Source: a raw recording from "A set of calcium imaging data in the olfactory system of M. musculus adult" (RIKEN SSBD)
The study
In vivo two-photon GCaMP imaging of the adult mouse olfactory system, from sensory neurons to mitral/tufted cells. The collection compares activity during nasal airflow (natural breathing, artificial sniffing or continuous flow) and during odors at several dilutions. This is one recording of many and was not chosen for what it shows.

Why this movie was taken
It is one odor trial in a living, tracheotomized mouse. The target is mitral/tufted cells expressing GCaMP3 (brighter when calcium rises), probably their dendrites in glomeruli (inferred). Odor: octylamine 1:100 (inferred from the label 'Oct100'), for 12 s. Onset, about 55 s, was not recorded; it is inferred from signal timing in sampled trials of the series, so the end would be near 67 s. Artificial sniffing, one cycle per 0.6 s, is also inferred. Both panels show the same 382 x 24 µm strip, 0.66 µm per pixel. Top: fluorescence, lightly smoothed. Bottom: dF/F against the 48-53 s mean, 4 µm blur: black no change, red +30%, yellow +80%, white +150% or more, blue -25%, cyan -50%. 285 frames, each the mean of 3 scans, 0.098 s apart, cover 48.0-75.8 s of 81 s. Motion and bleaching are uncorrected; detector offset is not subtracted.

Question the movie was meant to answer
Does calcium signal in this strip change around the odor exposure or with the sniff cycle, and if so where and when?

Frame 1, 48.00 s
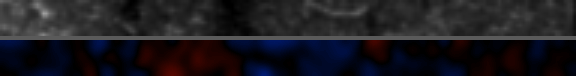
Mitral and tufted cells, the output neurons of the olfactory bulb, are resting here between inferred odor exposures, with GCaMP3 reporting calcium in what are probably their dendrites. Each cell normally sends one apical dendrite into a single glomerulus, where axons of sensory neurons sharing one odorant receptor release glutamate onto it. Depolarization and spikes that spread through the dendrite open calcium channels, while periglomerular and granule cells inhibit it. Sensory neurons also respond to airflow itself, so the tracheotomy matters: it separates breathing from nasal flow, letting the experimenter impose sniffs and then add octylamine, an amine, at about 55 s.

At 48 s the strip shows dim, grainy neuropil, one thin curved process that is probably a dendrite, and a few brighter spots that could be cell bodies or dendrite tufts. The dark gaps between neuropil patches are probably blood vessels or glomerular borders. Calcium sits near baseline: the neuropil between two dark gaps averages only about 4% above its 48-53 s mean (8% at most), and its neighbour is slightly below. That patchwork could reflect sniff-coupled or spontaneous activity, but a single frame cannot separate these from photon noise or small brain movements.

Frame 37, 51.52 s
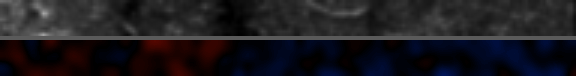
The mitral and tufted cells are not silent at rest: most of the strip pulses in what is almost certainly the artificial sniff rhythm. Calcium in the bright-spot region and in the tissue beyond the wider gap peaks at about 48.4, 49.0, 49.6, 50.2, 50.7 and 51.3 s, one pulse per 0.6 s, swinging about 4% either side of the mean near the bright spots and 2-3% farthest from them. Each sniff probably stirs sensory neurons mechanically, and they release glutamate onto these dendrites; in rats, clean air drawn through the nose also gives the bulb a slow rhythm that vanishes without nasal flow (PMC3027679). The brief strip-wide rise near 50.7 s is one of these pulses, a little larger than its neighbours.

The neuropil between the two dark gaps behaves differently. It shows no 0.6 s pulse and wanders slowly instead, about 8% below its mean near 48.9 s and 10% above at 51.1-51.3 s. Because it lies between territories that do pulse, and nothing shifts sideways with the rhythm, whole-field motion is a poor explanation for the pulses. Its glomerulus may receive little airflow-driven input, and its slow rise is probably spontaneous.

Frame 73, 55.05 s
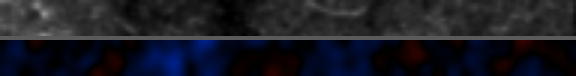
The mitral and tufted cells still show no octylamine response as the inferred odor onset arrives at about 55 s; the sniff rhythm simply continues. Pulses peak near 51.9, 52.5, 53.1, 53.7 and 54.3 s in the bright-spot region and beyond the wider gap, within about 8% of baseline, so airflow-driven glutamate release is probably still the main input. The brightening near 53.2 s is one such pulse beyond the wider gap, coinciding with a slow rise of about 8% between the gaps; the bright-spot region pulses more weakly there.

The neuropil between the gaps again ignores the rhythm. It falls below its mean from about 53.9 s and is 8% low at 55.05 s. Fewer spontaneous spikes, or inhibition from periglomerular and granule cells, could lower calcium there, as could focus drift. The dip begins about a second before the inferred onset, so it is probably not odor-evoked suppression, and it could affect how a later response looks there.

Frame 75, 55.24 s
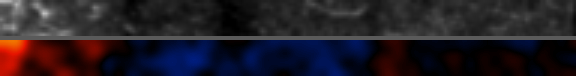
Mitral and tufted cells at the end of the strip beside the bright spots now begin a local calcium rise, probably the first octylamine response. Their neuropil goes from slightly below baseline at 55.05 s to about 7% above it at 55.15 s, then to about 20-45% above at 55.24 s. The bright-spot region joins more weakly, at about 7%. The spots hold their positions and other regions do not brighten alike, so sideways motion is an unlikely cause. An ordinary airflow burst is unlikely too, since the airflow pulses so far stayed within about 10%; the rise does start as the next pulse would be due, which suggests that this sniff carried the odor.

Sensory neurons tuned to octylamine probably release glutamate onto these dendrites, whose depolarization and spikes let calcium in. The steepest rise spans roughly 15-20 µm at the strip's edge, perhaps part of one glomerulus. Neuropil between the gaps stays below baseline, as it did earlier; the curved process's surroundings are also slightly low, too weakly to show lateral inhibition. Because onset was inferred from signal timing, the match is not independent proof of odor.

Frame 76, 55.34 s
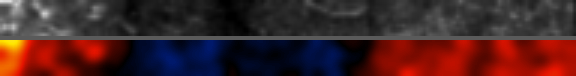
A second group of mitral and tufted dendrites now joins the response while the first keeps rising. Beyond the curved process, calcium in about 130 µm of neuropil goes from near baseline at 55.24 s to roughly 15-25% above it one frame later. At the opposite end, the edge neuropil climbs to about 35-70%, and the bright-spot region reaches about 16%. This makes noise an unlikely cause of the first rise.

The later start probably means a separate glomerulus, or more than one, since mouse glomeruli typically span 50-100 µm. Its sensory input may reach threshold later because of lower octylamine affinity or stronger local inhibition. The rise stops just past the curved process, and the neuropil between stays slightly below baseline, which fits separate inputs better than whole-field motion. The dip has not deepened, so it gives no evidence of new inhibition. Airflow alone is now a weak explanation, because this tissue rises in one frame by more than twice the height of its largest pulse before the odor.

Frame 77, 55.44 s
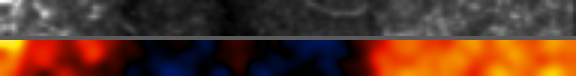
The second group of mitral and tufted dendrites is now rising fastest, while the group that responded first is slowing. Beyond the curved process, calcium climbs in one frame from roughly 15-25% to about 40-60% above baseline. The edge neuropil gains little and averages about 50%, and the bright-spot region gains only slightly, to about 20%. The second group probably fires a strong burst as sensory glutamate release reaches its peak, with calcium entering faster than pumps remove it. The early group may be adapting, held back by periglomerular inhibition, or simply at the crest of one sniff's burst; one frame cannot say.

A weaker seam within the second group fills in too, so its roughly 130 µm could be one large glomerulus or neighbours with similar input. The rise still stops sharply near the curved process, where the middle neuropil stays near or slightly below baseline. It now far exceeds any pulse before the odor, so ordinary airflow input or tissue movement is a less likely explanation, though odor timing remains inferred.

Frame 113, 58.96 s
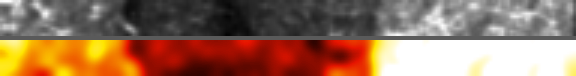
Successive sniffs now drive both groups of mitral and tufted dendrites, and other tissue is recruited. The second group climbs in two steps: to about 90% by 55.64 s, a pause, then past the 150% limit in most places by 56.12-56.22 s. It crests near 200% around 57.3 s by its fluorescence and ripples with each sniff. The early group pulses clearly, peaking near 56.1, 56.7, 57.3, 57.9 and 58.6 s and dropping about 10-20 percentage points between, so its pause at 55.44 s was the end of one sniff's burst. Its peaks grow from about 30% to 65-70% on average. Octylamine-driven glutamate release probably renews firing on each sniff before GCaMP3 can dim fully.

The neuropil between the gaps rises to about 25% by 56.7 s, then settles at 10-20% with little pulsing. Tissue between the wider gap and the sharp border stays near baseline until 56.5 s, then jumps to about 30-45% in the next second and pulses, as if its weaker input needed several sniffs. An oblique process beside the bright-spot region doubles in brightness. The curved process is only masked: it brightens by about 10-15% while its surroundings gain about 40%, and nothing shifts sideways, so focus drift is not needed to explain these changes.

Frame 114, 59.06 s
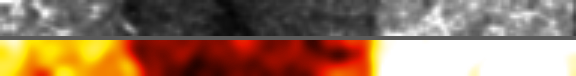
Both responding groups of mitral and tufted dendrites are now on the rising side of a sniff pulse, about four seconds into the inferred odor. In the early group, calcium bottomed out about 0.2 s ago and climbs by about 10 points in this tenth of a second, from 60% to 70% around the bright spots and from 80% to 95% at the edge. The second group's few remaining patches below the 150% limit shrink at the same time. The previous pulses crested at about 57.9 and 58.6 s, so this one arrives on schedule, probably as a fresh inhalation makes sensory neurons release glutamate again.

The weakly responding tissue between the groups has not joined yet: the neuropil between the gaps slips from 18% to 15%, and the part toward the sharp border holds at about 20%. That part also crested after the early group in the previous cycle, so a delay is expected rather than inhibition. The borders of both groups hold, so strong activity remains confined to the same territories, as expected if each receives its own sensory input.

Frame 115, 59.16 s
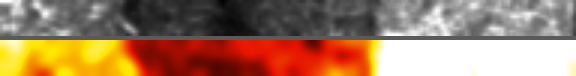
The sniff pulse now reaches the weakly responding dendrites, most clearly in the roughly 85 µm of neuropil between the wider gap and the second group's sharp border. Calcium there goes from about 20% to 30-37% above baseline in one frame, while the early group is already at its crest and gains only about 3 points. The neuropil between the gaps edges from 15% to 19%, and the second group remains at the display limit.

The step is more than twice any single-frame change in this tissue before odor, and the same sequence, early group first and this tissue about a tenth of a second later, ran one sniff earlier near 58.6 s. It is therefore probably a sniff-driven burst in cells with weaker octylamine or airflow input, which take longer to reach threshold; relayed excitation or release from brief inhibition could also delay them. Stray light from the second group could add to it near the border, but the rise does not simply fade with distance. The delay also argues against whole-field motion, which would move every territory at once.

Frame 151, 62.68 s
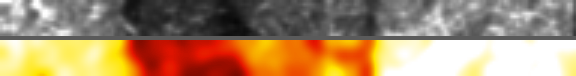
The mitral and tufted groups now follow different time courses under what is probably continuing odor, each still pulsing every 0.6 s. Dendrites between the wider gap and the second group's sharp border build over three sniffs, from peaks near 40% at 59.3 s to about 70% by 61 s, then hold, falling to 40-50% between pulses. They keep cresting roughly a tenth of a second after the early group. The rise is strong beside the gap, far from the second group, so stray light is a poor sole explanation. Tissue between the gaps stays lower, at 10-30%, and scarcely pulses.

The early group builds gradually, its peaks growing from about 80% to 120%. The second group declines: more of it drops below the 150% limit in each trough from about 60 s, and its estimated peaks fall from about 190% to 165%. Receptor adaptation, synaptic depression or growing inhibition could weaken it. Glutamate imaging in awake mice shows the same pairing, with strongly driven glomeruli adapting at high odor concentration while weakly driven ones are recruited slowly (PMC8059884). Opposite trends argue against uniform bleaching. The oblique process also loses some signal, as an adapting dendrite would.

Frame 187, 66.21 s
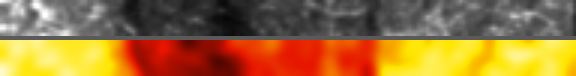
The second group of mitral and tufted dendrites keeps losing calcium before the inferred odor end near 67 s, while the early group largely holds. Compared at matching points of the sniff cycle, the second group's peaks fall from about 160% to 120% above baseline between 62.8 and 65.8 s, and its troughs from about 125% to 80%. Each sniff still lifts it by 30-40 points, so sensory input persists but the firing it produces declines. The early group's peaks slip only from about 120-125% to 120%. The tissue between the sharp border and the wider gap weakens mildly, its peaks from about 70% to 60%; at 66.21 s it is near the low point of a pulse, about 35-40%.

A decline over seconds is far slower than GCaMP3 decay, so firing is probably weakening under continuing odor through receptor adaptation, synaptic depression or inhibition. The unequal losses argue against uniform bleaching. The curved process stands out again from 64.45 s because its surroundings dim while it brightens slightly itself, which a return of focus alone would not predict. Tissue between the gaps drifts between about 20% and 40% with little sniff rhythm.

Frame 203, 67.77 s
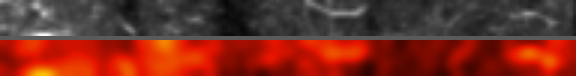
The two mitral and tufted groups are driven by two more sniffs and then lose their drive as the inferred odor ends. Calcium peaks near 66.4 s, dips at 66.70 s and peaks again at 66.99 s, with the early group swinging between about 118% and 86% and the second group between about 103% and 63% before regaining 88%. These are the last of the regular 0.6 s pulses that both groups have shown throughout the odor. The pulse due at about 67.6 s is missing: both groups fall steadily from 66.99 s, losing half their signal within 0.4 s.

By 67.77 s the second group averages 15-25% above baseline and the early group about 30%. This is far faster than the earlier decline and fits GCaMP3 decay and calcium removal once sensory glutamate release stops.

Neuropil between the gaps does not follow and drifts up from about 22% to 37%; relief from inhibition is possible, but so is its own slow activity. The curved process gains slightly, to about 50%, while its surroundings fall to under 20%, so its dendrite is probably still active. A short process in the second group is also slow to dim, perhaps from slower calcium clearance.

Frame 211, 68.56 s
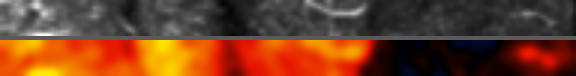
The mitral and tufted cells outside the second group fire again about a second after the inferred odor end. The early group reaches its low at about 67.87 s (30%), turns up by 68.07 s and peaks near 60-65% at 68.36 s before easing to 50%. The tissue between the wider gap and the sharp border follows 0.1-0.2 s later, from about 20% to 50%, easing to 40%. The part between the gaps rises last, from about 32% at 68.16 s to 62% at 68.56 s, well above its 10-40% under odor. The curved process itself roughly doubles over its pre-odor level, brighter than at any time during the odor.

This looks like an off-response, probably rebound firing as inhibition from periglomerular and granule cells lifts, restarted by a sniff. Offset responses are known in the juxtaglomerular neurons of mouse bulb (PMC3578271). Lingering odor or returning airflow drive could also contribute.

The second group instead falls almost to baseline, with only a short process still clearly above it, so these dendrites stay unresponsive to the sniff that revives their neighbours. Opposite changes across that border, with the bright spots and curved process staying sharp, argue against whole-field motion.

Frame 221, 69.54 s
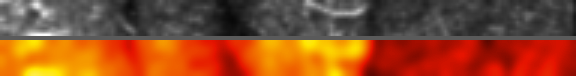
The mitral and tufted cells keep up their post-odor activity and pulse again with the sniffs, and the second group rejoins. Calcium peaks near 68.95 and 69.54 s in the early group and in the tissue between the wider gap and the sharp border, where it swings from about 40% to 65%, down to 50%, then back to 60%. The second group goes from near baseline to about 13-22% at 68.95 s, slips to 6-10% and reaches about 25%, as inhibition or adaptation wears off and airflow, perhaps with residual odor, drives it once more. These pulses are about twice the size of those before the odor and 0.6 s apart, so flicker does not explain them. Sniff-linked axial motion cannot be excluded, but tissue between the gaps does not share the rhythm.

Dendrites between the gaps peak near 70% at 68.75-68.95 s, then fall to about 45% without a rebound on the next sniff, so they follow a slower course of their own. The short process within the second group loses most of its excess signal, probably through calcium clearance.

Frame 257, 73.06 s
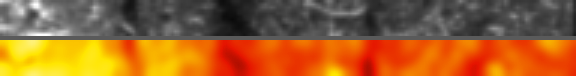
The mitral and tufted cells stay above their pre-odor calcium level about six seconds after the inferred odor end, pulsing with every sniff while each group's level drifts. The second group climbs slowly beneath its pulses: its troughs rise from about 12% to 27% above baseline and its peaks from about 30% to 50%, probably as its dendrites recover from adaptation or inhibition and answer plain airflow again. Its pulses are now several times larger than before the odor. The early group strengthens too, from peaks near 60% to 80-85%. Dendrites between the wider gap and the sharp border decline, peaks from about 60% to 45%, so their off-response is fading and the contrast across that border nearly vanishes.

Dendrites between the gaps hold at 50-60%, dip to about 40% near 71.1-71.5 s, climb to 74% at 72.4 s, dip again and return to about 63%. These swings last one to two seconds and ignore the 0.6 s rhythm, so they probably reflect slow spontaneous firing or a local network rhythm rather than airflow.

Fine spots become clearer in the second group while the curved process loses its excess, so focus drift may contribute, but opposite trends make uniform bleaching a poor explanation.

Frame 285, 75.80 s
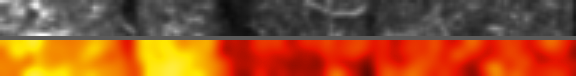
The mitral and tufted cells follow the artificial sniffs to the end, with dendritic calcium still elevated almost nine seconds after the inferred odor end. Calcium peaks near 73.2, 73.7, 74.3, 75.0 and 75.6 s in the early and second groups and beyond the wider gap, and 75.80 s falls on the way down from the last peak. The second group swings between about 30% and 55% above baseline and the early group between about 63% and 88%, probably because each sniff renews airflow-driven glutamate release. Tissue between the wider gap and the border swings between about 25% and 55%, its peaks still shrinking.

Calcium between the gaps keeps its own time: it rises to about 90% at 73.7 s, stays high to 74.2 s, rests near 62% until 75.4 s and rises to 85% at 75.7 s. It neither follows nor opposes the sniffs, so later, inhibition-delayed firing on the same rhythm does not explain it; slow spontaneous bursting, perhaps let loose by reduced inhibition, fits better.

Lasting elevation could mean continued drive, more effective airflow input after the odor, residual octylamine, or a small change of focus.

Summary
Sensory axons release glutamate onto mitral and tufted dendrites, depolarization lets calcium in, and local inhibition shapes the firing; GCaMP3 reports the calcium. From 48 to 55.05 s most of the strip pulsed every 0.6 s by about 2-4% either side of baseline, while tissue between the two dark gaps drifted slowly by up to 10% without that rhythm. Near the inferred odor onset, dendrites at the bright-spot end rose at 55.15-55.24 s, and a second group about 130 µm long followed at 55.34 s. The second group reached the 150% display limit by 56.2 s, crested near 200% around 57.3 s, then weakened through the rest of the odor; the early group built slowly to peaks near 120%. Tissue between them responded less and later. Both groups lost half their signal within 0.4 s after 66.99 s, the second falling almost to baseline by 68.56 s. The early group and the territories around the wider gap brightened again from about 68 s, perhaps through release from inhibition. At 75.80 s much of the strip was still elevated, most strongly between the gaps, so the system had not returned to its starting state.

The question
Yes, on both counts. Calcium clearly changes around the inferred odor period: compare 48.00 s with 55.34 s (two separate territories rising), 59.16 s (strong activity with a sharp border) and 67.77 s (collapse of the second group). Two repeat trials of the same strip show the same order, slow trends and revival after the odor, so these are not accidents of one trial. Whether octylamine caused them is less certain, because odor timing was inferred from signal timing and no clean-air trial is available. A steady 0.6 s rhythm runs through the whole movie in every territory except between the gaps: about 2-4% in amplitude before odor, 8-18% during it and 6-10% after. The unpulsed tissue in the middle, the lack of matching sideways shift and the differing delays make whole-field motion a poor explanation. No sniff trace was recorded, so the link to the sniff pump rests on the period.

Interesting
First, odor changes the timing of the rhythm as well as its size. Before it, territories crest within about 0.05 s of one another; during it, the tissue between the wider gap and the border crests 0.11-0.14 s after the bright-spot region, and about 0.04 s after it once the odor ends. Stronger input may reach threshold sooner in each sniff. Confidence is moderate to high that the delay is real, since the repeats agree, and low for its cause. Dilution series with a recorded sniff trace and a glutamate sensor would test it.

Second, the strongest territory adapted while the weaker ones built up, a pairing seen in glutamate imaging of awake mice at high concentration (PMC8059884). That would place the difference partly in sensory input, though inhibition could do the same. Imaging sensory axons and mitral/tufted dendrites together would separate them.

Third, tissue between the gaps ignores the sniffs and was brighter after the odor (62% at 68.56 s, about 85% at 75.7 s) than during it (10-40%), and the curved process nearly doubled in brightness at 68.6 s. This could be rebound from inhibition. Meanwhile the second group answered sniffs only weakly for about a second, then recovered with larger pulses than before odor. Confidence is high for these differences, low for their causes. Clean-air trials, a structural red marker and local GABA-receptor block would help.

